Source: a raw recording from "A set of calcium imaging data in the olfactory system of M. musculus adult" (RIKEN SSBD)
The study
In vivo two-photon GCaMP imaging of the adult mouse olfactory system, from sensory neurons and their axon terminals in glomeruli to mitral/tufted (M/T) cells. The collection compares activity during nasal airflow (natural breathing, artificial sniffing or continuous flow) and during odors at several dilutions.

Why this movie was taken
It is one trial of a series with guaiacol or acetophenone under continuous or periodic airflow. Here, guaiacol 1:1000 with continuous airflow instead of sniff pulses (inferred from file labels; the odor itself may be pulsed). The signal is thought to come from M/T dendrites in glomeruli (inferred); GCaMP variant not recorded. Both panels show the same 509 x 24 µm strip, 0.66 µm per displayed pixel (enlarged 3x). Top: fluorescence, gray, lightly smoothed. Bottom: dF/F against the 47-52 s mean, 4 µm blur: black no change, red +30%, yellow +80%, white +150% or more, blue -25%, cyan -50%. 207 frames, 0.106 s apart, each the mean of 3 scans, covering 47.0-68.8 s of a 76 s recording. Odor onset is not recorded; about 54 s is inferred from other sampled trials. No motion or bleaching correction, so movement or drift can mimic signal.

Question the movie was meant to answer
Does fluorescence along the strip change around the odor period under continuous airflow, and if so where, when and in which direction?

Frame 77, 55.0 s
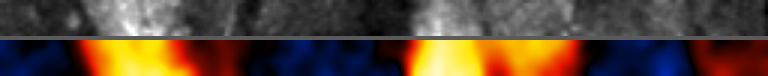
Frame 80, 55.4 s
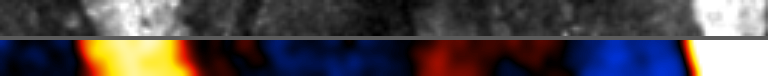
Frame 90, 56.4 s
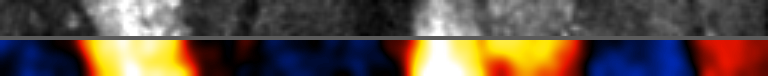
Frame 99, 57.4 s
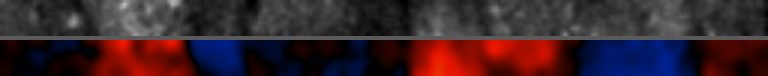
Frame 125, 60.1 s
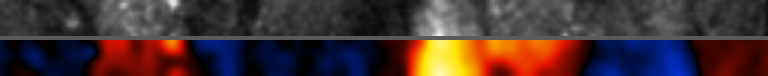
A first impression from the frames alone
The largest surge belongs to a dim region that fires late and then hardly repeats. This region goes from slightly raised at 55.0 s to above 150% by 55.3-55.4 s, stays there until about 55.7 s, and then nearly fails while the other glomeruli burst nine more times. Its small later rises come about 0.3 s after the first responder's bursts. A very large first response followed by near-complete failure suggests strong paired-pulse depression, receptor desensitization, or lasting feedforward inhibition. The low resting signal suggests little tonic calcium, unlike the suppressed patch. The repeated delay means that it still receives the rhythm.

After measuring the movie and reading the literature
One smell-map spot flares, then fades fast
In a living mouse, one patch of the brain's first smell centre flares about a fifth of a second after its neighbours on the first pulse of guaiacol and almost stops responding within three pulses, in all 4 guaiacol trials of one field; with a stronger dose of another odor (2 trials) it fades more slowly while its neighbours go quiet, and the cause of the fading was not tested.

Untested first. No mechanism has been tested here: there is no terminal imaging, valve record or drug, and dose differs between the two odors. All counts are trials of one glomerulus in one field, probably one animal.

What is seen. The olfactory bulb's glomeruli each collect one receptor type. On the first guaiacol pulse the glomerulus at the right edge rises 0.19 s after the two central glomeruli and 0.14 s after the left one, and gives the largest surge in the strip, at least +207 units against +139 and +129. It then collapses: window means 139, 121, 27, then 5-11, while the central pair hold steady and the left one fades. The second value is largely the tail of a long first response, so failure is secure only from about the third cycle. The collapse occurs in 4 of 4 guaiacol trials, two with continuous and two with periodic airflow, so continuous flow does not cause it.

Could processing produce it? The display clips the peak, but edge columns without clipping give the same lag and collapse. Scan averaging and smoothing are too small to create either. The border is fixed and sharp.

Acetophenone 1:100, 2 of 2 trials. The same glomerulus surges again but fades more slowly, 191-197, about 150, 90, 57, 35, reaching about 5 by the tenth window, while the other three fall below baseline after the first pulses. So failing after a first response is not peculiar to this tissue. The difference between stimuli is one of rate, about two- to fourfold, not of kind.

What counts against the first reader. Resting dimness does not explain the collapse: a central glomerulus is equally dim and does not depress, and the late region drops below baseline after odor. The half-cycle-late ripple is specific in 3 of 4 guaiacol trials but marginal in this one, where control tissue has a similar ripple at a similar phase.

Inferred explanation. Stimulus-dependent adaptation of the drive is most likely; its site is open. Nearest in print is imaging of glutamate and calcium on mitral/tufted dendrites, where transients become strongly adapting at higher concentration, with input and output correlated. Against a purely sensory site, another study found output adapting with stable input. Against a simple dose account, this glomerulus fades more slowly at the tenfold stronger dilution, though the odor differs. Inhibition from persistently firing neighbours remains possible, but the late glomerulus also declines when they are silent. A special first pulse remains possible too: the first interval between bursts is 0.74 s against about 0.6 later.

Standing. Solid observation, mechanism undecided, source paper not found. What is new is only this instance of a known kind of behaviour. Imaging this glomerulus's sensory terminals with a valve record, at matched doses, would decide.

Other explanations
1) Interglomerular or other feedforward inhibition: about 20%, untested. For: C1/C2 keep firing when the late region fails and are silent when it declines slowly; columns 600-690 are depressed in all 6 trials. Against: C1's second burst is full-size while the late region is still bright; the late region also declines when C1/C2/L are silent. Two stimuli in one field cannot separate this from different affinities.
2) A distinct first odor pulse: about 15% as main cause, untestable without a valve trace. For: the first C1-C1 interval is 0.74 s against about 0.6 later; C1's first burst is smaller and shorter; a steep-threshold glomerulus could respond only to an initial overshoot. The guaiacol delivery was not checked by the acetophenone trials. Against: L is about equal on pulses 1 and 2; C1/C2 hold steady from pulse 3 to 10; later acetophenone pulses do reach this glomerulus.
3) Motion, bleaching, focus: below 2%.
4) Indicator saturation or slow indicator decay: can blur cycle 2 and lengthen the surge, but not remove cycles 4-10.
5) Lasting exhaustion: rejected across trials; within a trial, movie 29 shows an unexplained rise of about +98 units at 74-76 s, with slight shift and small whole-field changes.

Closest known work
Nearest: PMC8059884 (Moran et al. 2021; passages read). Same: M/T glomeruli in living mice facilitate, adapt or are suppressed across repeated inhalations, depending on odor and concentration, with glutamate and calcium correlated. Differs: other odors, no continuous v periodic airflow. What is left as new: only this instance, a late, very large response that collapses by the third cycle with both airflow modes.
PMC8474650 (passages read): M/T glomerular output declines over repeated odor presentations with relatively stable input. Differs: separate presentations, not 0.6 s pulses.
PMC8578712 (passages read): blocking multisynaptic excitation modestly reduces adaptation after the first inhalation.
PMC6597857 (passages read): diverse latency and duration of M/T inhalation responses; matches the delay and length.
PMC11908152 (preprint; passages read): non-monotonic M/T glomeruli, explicitly not rapid adaptation.
PMC7198493 (passages read): normal sensory neurons under 2 Hz pulses fire strongly and then settle; neurons without OMP fall silent.
Not opened: PMC4672005, PMC4585128, PMC6397952.

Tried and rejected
Motion, drift, bleaching. Display clipping: it hides the true peak but leaves lag and collapse unchanged in unclipped edge columns. Averaging of 3 scans (0.106 s) and spatial smoothing: cannot create a 0.19 s lag between regions or a tenfold fall, though the 0.03-0.04 s lag behind L with acetophenone is below one frame and not claimed. The dF/F panel is not used for sizes because its colours saturate. The excerpt starts at 47 s and ends at 68.8 s, so earlier odor history and late recovery are unseen. Ripple: first judged possibly shared; re-tested against control and dark tissue, specific in 3 of 4 guaiacol trials, marginal in the main movie. My own earlier contrast, that the region 'keeps bursting' with acetophenone, was too strong: it fades there too, more slowly. Continuous airflow as cause: rejected, as periodic trials 31 and 32 show the same. Low resting brightness as cause: rejected.

